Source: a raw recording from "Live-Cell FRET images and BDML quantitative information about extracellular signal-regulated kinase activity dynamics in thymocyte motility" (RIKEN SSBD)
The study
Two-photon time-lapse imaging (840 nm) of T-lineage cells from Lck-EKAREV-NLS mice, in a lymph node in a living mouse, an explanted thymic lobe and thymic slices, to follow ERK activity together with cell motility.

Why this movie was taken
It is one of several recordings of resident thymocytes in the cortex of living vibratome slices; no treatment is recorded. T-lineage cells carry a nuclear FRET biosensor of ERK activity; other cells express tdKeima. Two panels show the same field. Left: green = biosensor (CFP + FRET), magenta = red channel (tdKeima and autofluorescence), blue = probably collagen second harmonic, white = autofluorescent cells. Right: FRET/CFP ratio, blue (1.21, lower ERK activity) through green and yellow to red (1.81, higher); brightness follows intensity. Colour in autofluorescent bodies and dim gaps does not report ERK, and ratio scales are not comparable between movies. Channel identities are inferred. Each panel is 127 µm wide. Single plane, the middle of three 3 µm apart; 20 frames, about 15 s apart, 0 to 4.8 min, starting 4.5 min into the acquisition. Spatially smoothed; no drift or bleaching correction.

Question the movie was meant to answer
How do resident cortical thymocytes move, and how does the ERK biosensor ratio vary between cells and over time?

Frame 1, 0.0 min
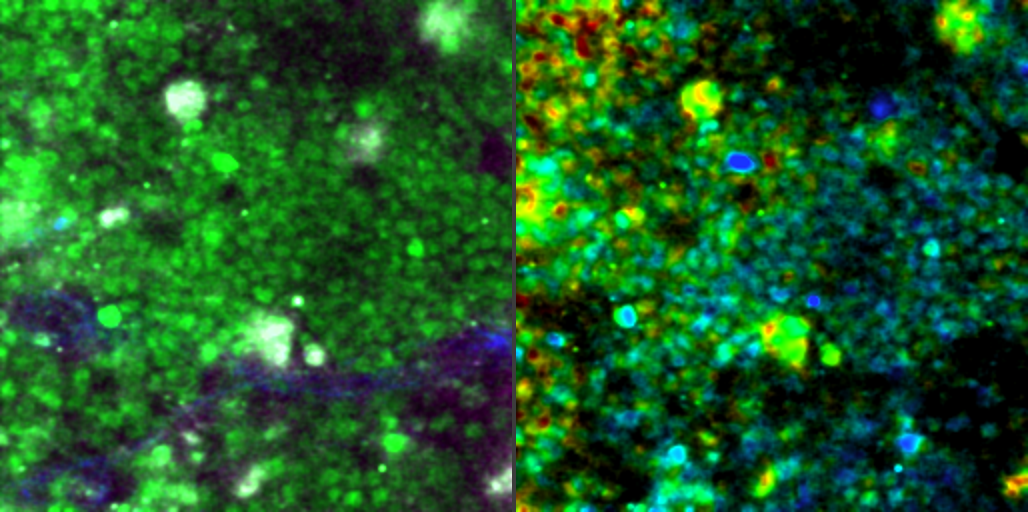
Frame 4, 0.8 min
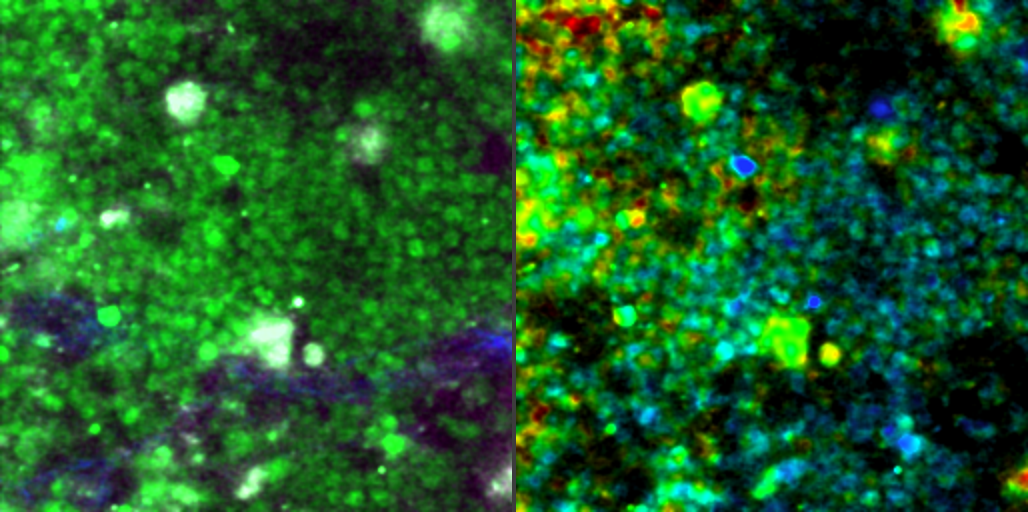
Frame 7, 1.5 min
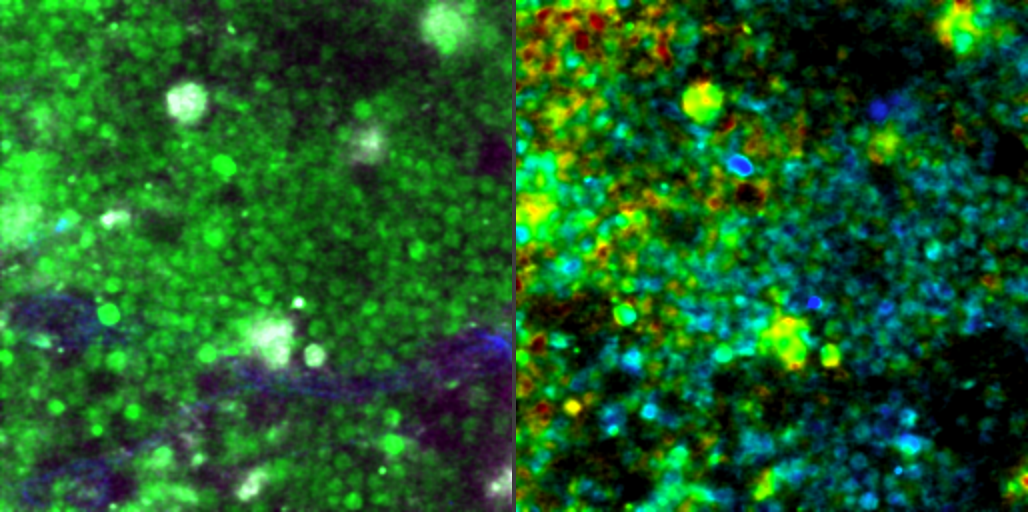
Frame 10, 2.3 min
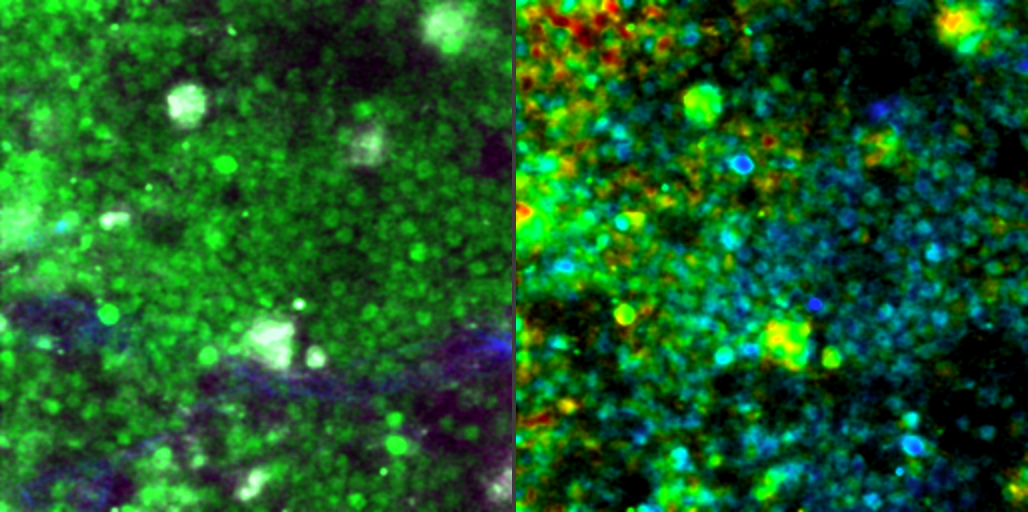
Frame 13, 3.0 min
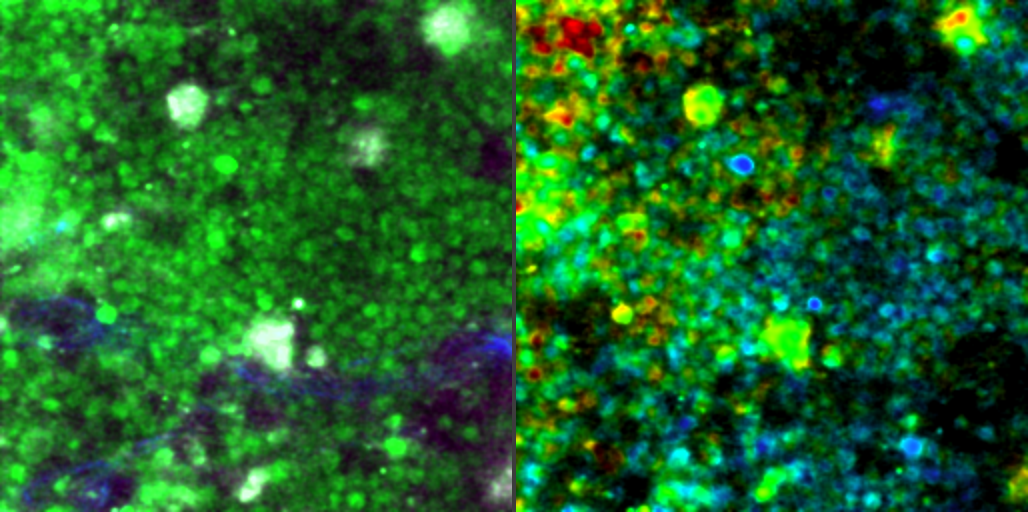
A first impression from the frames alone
One thymocyte warms over minutes, then its nucleus shrinks while the ratio stays high. Seen: the nucleus goes from a low-to-middling ratio (about 1.3) to a high one (about 1.6) by 2.5-3.0 min and stays warm. Its profile is about 5 µm wide until then and shrinks mostly afterwards, to a small remnant by 4.8 min. Nearby bright nuclei and autofluorescent bodies show no such trend. Inference: ERK activation over minutes followed by rounding or departure in depth is plausible. The sequence also suits early death, because condensation or crowding of the sensor could raise FRET without ERK. Acidification or linker cleavage would be expected to lower the ratio, so they fit poorly. The order, ratio first and shrinkage second, is what makes it worth following.

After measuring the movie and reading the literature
One thymocyte's ERK signal climbs while it fades
In a living slice of mouse thymus, one unusually bright and nearly stationary cell changed from a low to a high ERK-sensor reading within about three minutes while its visible outline faded and shrank, and this single-plane display cannot tell whether it switched on ERK, was dying, was moving out of the plane, or was misread while too bright.

What is missing comes first. Nothing here tests ERK itself, death, or movement in depth: there are no raw channel counts, other planes, inhibitor, or death dye. This is one cell.

Seen: a round, bright, green-only nucleus beside the collagen patch changes colour. Its median FRET/CFP ratio climbs from about 1.4 to 1.63 in the first 2.5 min, then stays near 1.62-1.70 until a lower value in the last two frames. Of 92 tracked bright objects in four movies, it alone gains more than 0.15. In a broader survey of 281 nuclei it has the largest rise, 0.234, but not by much: a nucleus in another movie, on a different ratio scale, rises 0.216 and one falls 0.247. The field mean is constant to 0.01.

The claimed order does not survive. By outline area the half-change comes at frame 14, after the ratio's at frame 9. But the core is clipped by the display, and fits allowing for clipping put the half-loss of signal at frames 10-11, not distinguishable from the ratio. Clipping can therefore make ratio appear to lead, and a single plane can make exit in depth look like shrinkage. Fading with little change in fitted diameter suits a nucleus leaving the plane better than a condensing one (inference).

Does fading create the warm colour? Not as a rule: of 16 objects losing over 30% of area, the other 15 changed by only -0.07 to +0.05. After frame 11 this cell keeps fading without a matching ratio change, and late values exceed the surrounding ring. Against my reading, signal and ratio are strongly coupled during the rise (r = -0.84), the lowest ratio lies exactly in the brightest core, that dip disappears as the cell dims, the outline jumps at frame 5, and the comparison cells mostly started dimmer. Detector compression or an overlapping nucleus is not excluded.

I favour a genuine ratio rise, probably ERK onset, in a nearly stationary cell (net 2.3 um) that also leaves the plane (40%); optical or detector effect 35%; dying cell 20%; other 5%. In thymic slices, timed thymocyte deaths coincided with phagocyte contact; no phagocyte is identifiable here.

The nearest paper opened is the source, PMC6277225. It says spontaneous pulses were rare in intact-lobe cortex, groups 5-min cortical tracks by starting ratio, and analyses fluctuations in overlaid CD4 cells. What remains is one possible example of an event it already calls rare, not a new phenomenon. Deciding test: sum CFP and FRET separately over three planes and check raw values against the detector ceiling.

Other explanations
1. Optical or detector effect, ~35%. The FRET channel was compressed while the nucleus was brightest, or a low-ratio nucleus left and haze (ring 1.50-1.57) or a second nucleus replaced it. For: core 1.32 against rim 1.46-1.49 in frames 1-3, a dip that vanishes as the cell dims; large bright green detections in this movie average 1.36 against 1.53 for small ones, though these come from only about three cells; outline changes shape and jumps about 1.5 um at frame 5. Against: late values (1.62-1.70) exceed the ring, so haze alone cannot give them; (162,224) and (442,394), same field, end at 1.31 and 1.32 at fitted amplitudes near 200-260; large-object ratios are not low in 0422 (1.49) or 0513 (1.31) relative to small ones.
2. Dying cell, ~20% (condensation, sensor crowding, or preferential CFP loss). For: round, very bright, almost immobile, fading. Against: no fragmentation; fitted diameter near 5 um until about frame 15; signal falls, whereas a condensing nucleus should brighten; PMC3660248 places chromatin change with membrane permeabilisation and phagocyte contact. No phagocyte is identifiable here.
3. Drift, bleaching, or display scaling as the sole cause, <5%: field ratio and position are stable.

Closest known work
PMC6277225 (opened), nearest: same sensor, tissue and dataset. Same: single-cell heterogeneity, ratio change over minutes, high-ratio cortical cells that hardly move. Differs: cortical pulses called rare; no shrinkage described in the passages read. Left as new: one possible example of a rise in a resident cortical thymocyte, with unexplained fading.
PMC3660248 (opened): live thymocyte death in slices during negative selection; 31 of 31 deaths in contact with phagocytes. Differs: dyes, no ERK readout, medulla, antigen-driven.
PMC7609743 (opened): Fas-induced thymocyte death in slices over hours; no ERK readout in the passages read.
PMC10257726 (abstract opening only): ERK pulses with EKAREV-NLS in embryonic stem cells.
PMC9499537 and PMC11308913 (abstract openings only): apoptosis-induced ERK waves in epithelium; not thymocytes.

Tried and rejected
The first segmentation merged with background after frame 10; those rows of a check are discarded and replaced by a check. Shrinking objects as a class do not warm: 1 of 16. Low-ratio bright cells do not all drift up: (162,224) rises 0.05 with its core clipped at the 1.21 floor, (442,394) is flat. A dimmer-nucleus survey with 1.0 um linking found 0 of 217 rises >=0.2 but lost the focal cell, so it was not a valid negative; at 1.6 um it recovers the cell and finds a second rise of 0.216 and a fall of 0.247. No brightness-matched control was found. Censored fits are degenerate in radius and amplitude and used only for trend. Could display processing produce it? Clipping can and probably does create the apparent ratio-then-shrinkage order; single-plane excerpting can create the shrinkage; 1 um smoothing mixes core and rim but cannot alone give late values above the ring; detector compression in raw data remains possible. The cell was chosen by eye, so its rank is descriptive, not a p-value.

